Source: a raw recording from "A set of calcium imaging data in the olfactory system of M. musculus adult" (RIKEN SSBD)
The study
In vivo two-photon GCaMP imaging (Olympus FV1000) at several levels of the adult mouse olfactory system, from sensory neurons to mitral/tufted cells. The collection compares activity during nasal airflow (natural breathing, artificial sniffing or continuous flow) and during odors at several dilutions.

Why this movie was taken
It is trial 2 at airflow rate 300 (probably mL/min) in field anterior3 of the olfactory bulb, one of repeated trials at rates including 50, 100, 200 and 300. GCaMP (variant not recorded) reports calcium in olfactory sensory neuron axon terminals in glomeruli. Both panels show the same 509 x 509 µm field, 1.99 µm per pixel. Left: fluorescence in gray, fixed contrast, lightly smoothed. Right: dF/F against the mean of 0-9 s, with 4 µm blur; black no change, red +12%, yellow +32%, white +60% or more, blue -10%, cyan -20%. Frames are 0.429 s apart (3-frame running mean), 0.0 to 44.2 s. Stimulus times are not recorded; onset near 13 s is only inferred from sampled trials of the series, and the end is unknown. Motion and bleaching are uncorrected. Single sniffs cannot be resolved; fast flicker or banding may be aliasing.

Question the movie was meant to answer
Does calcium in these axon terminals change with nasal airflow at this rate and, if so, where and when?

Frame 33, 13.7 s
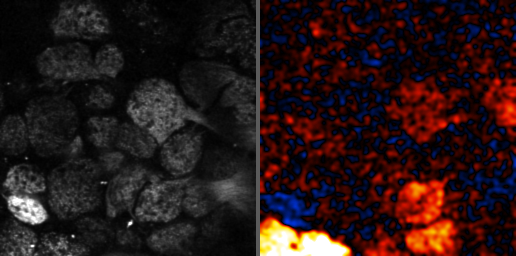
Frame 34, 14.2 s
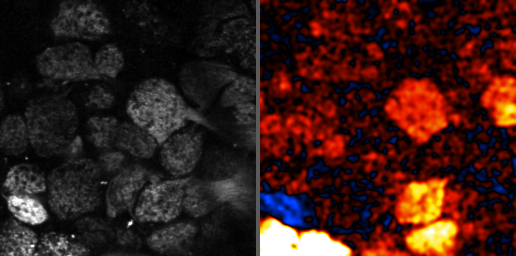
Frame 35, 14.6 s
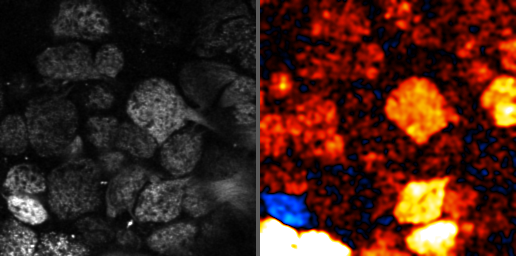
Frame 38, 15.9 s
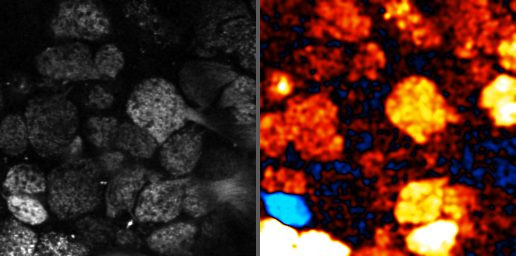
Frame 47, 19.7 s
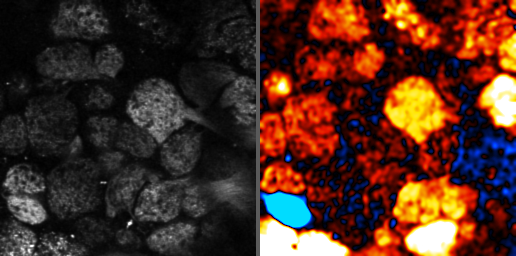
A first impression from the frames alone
Flow-linked, reversible loss of about 40% of resting fluorescence in one glomerulus while adjacent glomeruli are excited. Seen: this glomerulus dips about 4% at 13.7 s and about 20% by 15.9 s, levels near 40% down in raw fluorescence by about 19-22 s, turns near 24 s when the excited glomeruli collapse, and is near zero by 31-35 s. The fall fills its outline, its mottle stays crisp, and the glomerulus touching it above rises about 11%. My notes record the fall in all four trials at this rate, and smaller at 100 and 50. Inference: at least about 40% of its resting brightness is calcium-dependent, so its sensory neurons or terminals are probably tonically active at rest and are silenced by flow. The background describes flow as a possible activator and does not predict a glomerulus that flow turns down.

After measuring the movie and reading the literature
Nasal airflow dims one bright smell-input cluster
In one field of a mouse's smell centre, 1 of 22 clusters of smell-nerve endings lost about 40% of its calcium-sensor light while strong air flowed through the nose and regained it afterwards, while most of the others brightened; the cause was not tested.

The tests that would settle the cause could not be run: no reference fluorophore, z-stack, drug, blocked nostril, filtered air or recording from the nose. All movies show one field of presumably one animal, so this is one glomerulus.

Before airflow, a small glomerulus at the lower left is several times brighter than almost all others. When flow starts it dims: 4% by 13.7 s, 22% by 15.9 s, about 40% by 19-23 s. It turns at about 23-24 s, when the excited glomeruli collapse, and is at baseline by 34-36 s. The dip appears in 6 of 6 movies, at about -41% (rate 300, three trials), -35% (200), -26% (100) and -18% (50). Among 22 glomeruli outlined, it is the only one to fall in 4 of 4 movies at 300 and 200, while 13-16 brighten. At lower flow it is not alone: 7 of 22 fall at 100 and 3 of 22 at 50. The trial at 100 also has a 7% drop in the nerve region, so part of that is probably field-wide dimming.

Processing did not produce it. Clipped pixels hide some of the loss; unclipped pixels alone give -41%, or -35% without gamma correction, and the separate dF/F panel agrees until it clips at -20%. Averaging three frames only blurs timing. Movement is the main measured worry: the tissue shifts about 1 µm at high flow, a bright speck loses 14%, and the image match of a reference glomerulus falls to 0.931. But that glomerulus keeps its sharpness and brightness, the touching glomerulus brightens by 15-20% at 300, and at rate 50 the dip remains with almost no movement.

A fall of calcium in tonically loaded terminals is therefore well supported, though inferred. That the neurons fire at rest, or are 'silenced', is untested.

The cause is open. Summed field activity fails at low flow. A rate-graded flow step fits all traces (R2 0.968), but the right excited neighbour, with the same number of parameters, fits almost as well (0.962); flow predicts the left-out trial at 50 somewhat better (0.85 against 0.76). I put loss of drive in the nose at about 48% and presynaptic inhibition in the bulb at about 38%.

The probable source paper (Iwata et al. 2017) could not be opened, and these trials are labelled Fig1D, so it may show this. The nearest paper opened, PMC6768483, reports mild suppression of dorsal sensory responses by pressure changes; odor-driven inhibition of sensory input is also known. What is left as new is one tonically bright sensory glomerulus turned down in a graded way by airflow.

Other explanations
1. Presynaptic inhibition (GABA-B or D2) driven by the strongly excited glomeruli nearby, about 38%. For: the right leader alone fits R2 0.962 and the left 0.952, against 0.968 for flow; the fall starts with or up to 1.3 s after theirs. Against: fit at 50 is 0.79-0.81 against 0.86; the touching upper glomerulus rises at 300; PMC7335155 states that GABA-B reduction is largely intraglomerular. Glomeruli outside the field are unseen. Not excluded.
2. Axial or lateral movement, about 5%. For: 0.5 px shift, one speck -14%, reference correlation falling to 0.931 at 300. Against: unchanged sharpness, all unsaturated pixels falling, opposite sign in the touching partner, dip at 50 with almost no movement.
3. Haemodynamic dimming, about 4%. For: nerve region -3 to -7% in the 100-300 trials, and 7 of 22 ROIs down at 100. Against: far smaller than the target's loss and not confined to a glomerular outline.
4. pH quenching or other calcium-independent change of GCaMP, about 3%. Not testable here.
5. Display processing, about 1%. Clipping hides part of the loss; the 3-frame mean only blurs timing by about 0.4 s; the two panels agree.

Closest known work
Nearest opened: PMC6768483 (passages): OSN input to dorsal and lateral bulb under changing air and vacuum rates; the dorsal bulb shows mild response suppression to pressure changes, and the lateral bulb responds negatively to positive pressure change. Same: flow or pressure can lower OSN signals. Left as new: one tonically bright glomerulus that loses about 40% throughout flow, graded with rate, among excited neighbours.
PMC7335155 (passages): OMP-GCaMP3; inhibitory odor responses more easily detected in glomeruli than in OSN somata. Differs: odors.
PMC13116878 (passages): stable, uneven basal glomerular activity; nostril plugging lowers it; cites airflow-induced responses in about 50% of glomeruli. Differs: plugging lowers activity, the opposite sign; awake; not terminal-only.
PMC3578271 (passages): odor-inhibited glomeruli, argued to be postsynaptic because never seen in receptor terminals up to then.
PMC6597857 (passages): clean-air inhalation suppresses 21 of 231 superficial tufted cells; postsynaptic.
PMC2653044 (passages): CO2-sensitive necklace neurons, caudal; only a lead.
PMC9352350 (passages): nothing on suppressed sensory input in what was returned.
Not openable: Inagaki et al. 2020 Cell Reports (cited), odor inhibition in OSNs by its title.

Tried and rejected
Clipping, gamma, lateral drift, defocus, bleaching (the signal recovers) and field-wide summed activity were tested as the source of the dip; none explains it. Summed field activity fits the 50 and 100 trials badly (R2 0.15 each). Rejected: that this is the only suppressed glomerulus at every rate (7 of 22 down at 100, 3 of 22 at 50). Failed to decide: flow step against leaders (0.968 against 0.962). Small negative patches near (246,159) and (205,159) at 300 and a wide one near (225,171) at 100 lie in or near the dim or nerve-layer region and were not read as neural.

